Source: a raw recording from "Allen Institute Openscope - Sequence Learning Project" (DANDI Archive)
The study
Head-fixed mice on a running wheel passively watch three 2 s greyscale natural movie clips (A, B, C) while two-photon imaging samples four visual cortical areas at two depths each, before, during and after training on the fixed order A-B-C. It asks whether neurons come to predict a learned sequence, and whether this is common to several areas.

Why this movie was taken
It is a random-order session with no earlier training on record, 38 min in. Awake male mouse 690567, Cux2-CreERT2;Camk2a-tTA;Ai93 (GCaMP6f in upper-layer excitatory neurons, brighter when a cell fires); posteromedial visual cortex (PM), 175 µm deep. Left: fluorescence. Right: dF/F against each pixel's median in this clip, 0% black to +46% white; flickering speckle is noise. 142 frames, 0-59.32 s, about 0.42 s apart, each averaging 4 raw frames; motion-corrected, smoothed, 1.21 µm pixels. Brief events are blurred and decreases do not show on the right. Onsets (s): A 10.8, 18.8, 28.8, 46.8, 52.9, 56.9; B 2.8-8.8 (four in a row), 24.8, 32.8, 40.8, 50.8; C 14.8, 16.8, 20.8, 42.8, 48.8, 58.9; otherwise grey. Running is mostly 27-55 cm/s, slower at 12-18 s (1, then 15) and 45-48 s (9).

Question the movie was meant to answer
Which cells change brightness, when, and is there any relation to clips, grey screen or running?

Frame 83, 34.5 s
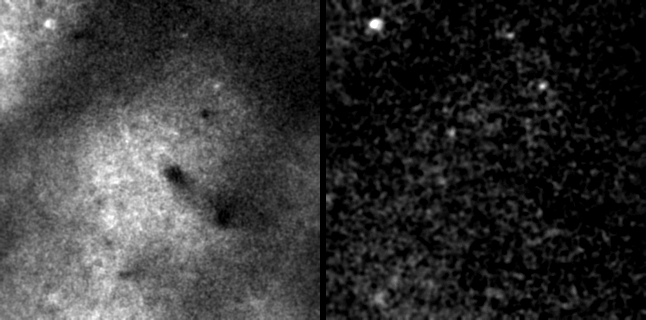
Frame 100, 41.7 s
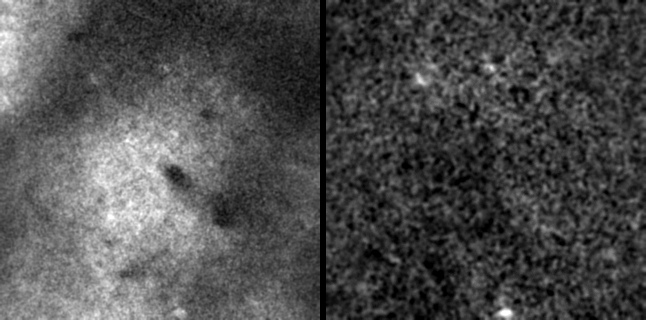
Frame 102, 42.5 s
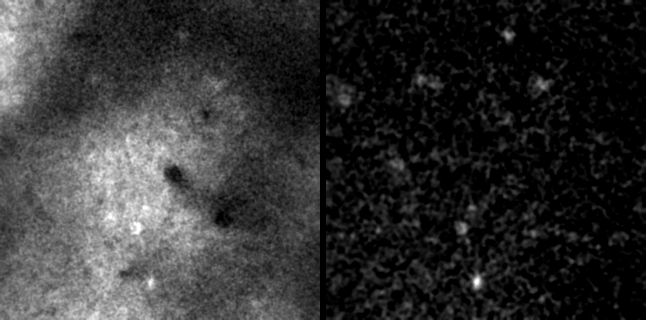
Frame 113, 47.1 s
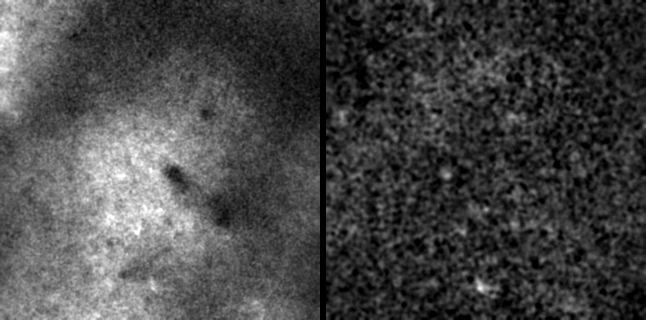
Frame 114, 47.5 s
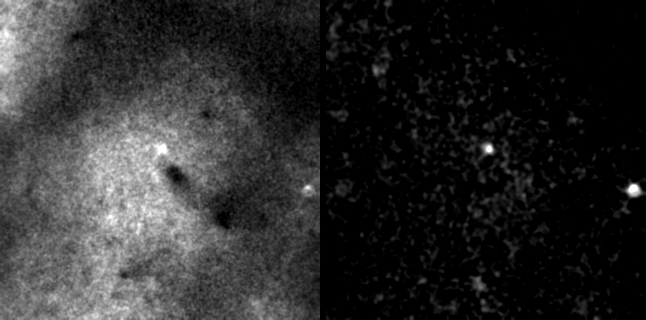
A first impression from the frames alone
One neuron stays raised for about 8 s across grey, clip B, clip C and grey again. Seen: the same site is raised at 37.0 and 38.7 s (grey), strongest at 40.4 s, clear at 41.7 and 42.1 s (B), hazy at 42.5 s, distinct at 43.8 s (C) and still faintly raised at 45.4 s (grey). Earlier notes follow it only to 42.5 s. Most other cells rise and clear within one to three frames at a fixed clip phase. Known: GCaMP6f decays far faster than 8 s, so one burst cannot explain this. Inference: prolonged or repeated spontaneous firing that ignores stimulus changes, perhaps a slow internal or arousal-linked state; a slow local calcium rise or a neighbouring process is also possible.

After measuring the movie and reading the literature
One cell's glow takes twelve seconds to fade
One of 78 active spots in a minute of mouse visual cortex brightened during a blank screen and took about 12 seconds to fade; three small spots that lit up with it went dark within a second or so, but whether the cell kept firing or merely cleared its calcium slowly could not be decided.

What could not be settled comes first. Whether the cell kept firing or its soma cleared slowly needs the raw 10 Hz trace and other events of the same cell; neither is available here. Whether it recurs needs the whole session. In the same field five days later the site is silent, but that session had no running and a fixed clip order.

What is seen is real. One spot on a faint cell body leaves baseline at 36.2 s, rises again to about +45% at 40.4 s, is clear at 45 s and measurable until about 52 s. It is 1 of 78 active sites here to last 8 s or more round its main peak; elsewhere 1 of 448 does, and none of those falls for 8 s or more. The first reader was right about the site and underestimated the time.

Both rises lie in six seconds of grey, before clip B. The claim that the cell 'ignores' clips is thus not shown: it may only be fading when they arrive. Earlier grey screens gave nothing, so no grey link is shown either.

A lobe 12 um away and two puncta 90-105 um away rise at the same two times. Over 41.2-43.3 s the soma keeps 74% of its earlier level and they keep 3-9%. If they are its processes, firing had mostly ended. That ownership is weak: the soma-seeded map at the puncta is no better than shifted controls, the lobe and puncta are unrelated outside the event, and 5 of 2,667 distant site pairs correlate as strongly. The two puncta do belong together (r about 0.65 outside the event, random pairs 0.19 at the 99th percentile).

Model fits are two-sided. Drive ending at 40.8 s fits if the decay constant is 5-6 s, and fails if it is 2 s or less. The first is long for GCaMP6f; the second means firing on through B and C. The late bump that would favour firing is not significant (1.5 SE).

Processing: averaging four frames hides fast transients, so a smooth decline could be a fast train; it cannot make a single-site 16 s rise. The clip median sets zero but the left panel gives the same result. Excerpting to 59 s means one event only. Optical spill from cells above or below is possible.

The nearest opened paper, PMC6974354, already reports slower somatic than dendritic kinetics. Only this one long example is left as new, in one cell of one mouse.

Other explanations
1. Continued firing through B and C (first reader): about 40%. For: usual indicator kinetics require it; deconvolution at 0.5-1 s puts drive out to 47-50 s, though that fit is flexible enough to fit noise. Against: the lobe 12 um from the soma shows nothing over 41.2-43.3 s (0.8 +/- 1.9%), but only if it belongs to the cell and weak spiking would show there.
2. Companions belong to other cells; about 50% as to identity, compatible with either cause. For: soma-seeded map reaches only 0.56-0.68 at the puncta, no better than shifted controls (0.53-0.71); the soma-punctum correlation 0.57 is among the top 5 of 2,667 far site pairs but not unique; upper lobe and puncta are uncorrelated outside the event (0.02, -0.02); puncta bumps at 16.8 and 26.9 s have no soma rise, that at 24.0 s does.
3. Astrocyte, about 7%: slow course and halo; Camk2a-tTA is listed for glia too (PMC5604087). Against: Cux2 restriction, two-frame first rise, no running onset.
4. Grey-driven response: n = 1; other grey periods, including 0-2.8 s, give nothing. About 10%, overlapping.
5. Epileptiform event, about 1%: those are brief and widespread.
6. Motion, focus, display artefact: 1-2%.

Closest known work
Nearest: PMC6974354 (opened, passages): V1 layer 5, GCaMP6s, soma and dendrites; says rise and decay are slower in the soma than in dendrites. Same: slower soma than thin companions. Differs: layer, indicator, area, and known ownership of the dendrites. Left as new: only one example of a roughly 5-6 s decline in a GCaMP6f layer 2/3 cell of PM.
PMC8060029 (opened, passages): spike-to-fluorescence in the same Cux2 line; 1-5 spike events, not long ones.
PMC4177405 (opened, passages): GCaMP6f half-decay 140 ms (Thy1 line) and 350 ms (AAV); nuclear filling as a sign of cell sickness.
PMC5524333 (opened, passages): astrocyte global rises over 5 s after locomotion onset; no onset here.
PMC5604087 (opened, passages): brief, widespread epileptiform events, 1 of 7 Cux2;Camk2a;Ai93 mice.
PMC11630621 (abstract only): plateau potentials and persistent firing in layer 2/3 cells, rat prefrontal slice; possible mechanism, untested.

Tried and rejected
Image shift (0.3 px or less) and saturation (none), a check. Handover to a neighbour: the centroid keeps within about 5 px and NMF separates the neighbour at (110,68), the extra spot at 41.2 s; but NMF did not separate the upper lobe from the soma, so some mutual optical spill is possible. Soma as the upper lobe convolved with an exponential: best constant 5.0 s, residual variance 22.7 against noise 16.8, so not a full account. Single-exponential fits are weak evidence by themselves: multi-bout sites give false long values, e.g. punctum (20,56) 4.8 s in this movie and AM (39,242) 6.4 s. My first version claimed two bouts and late bumps too firmly; the dip and bump fail their tests. First registration script failed, redone. Last search refused.

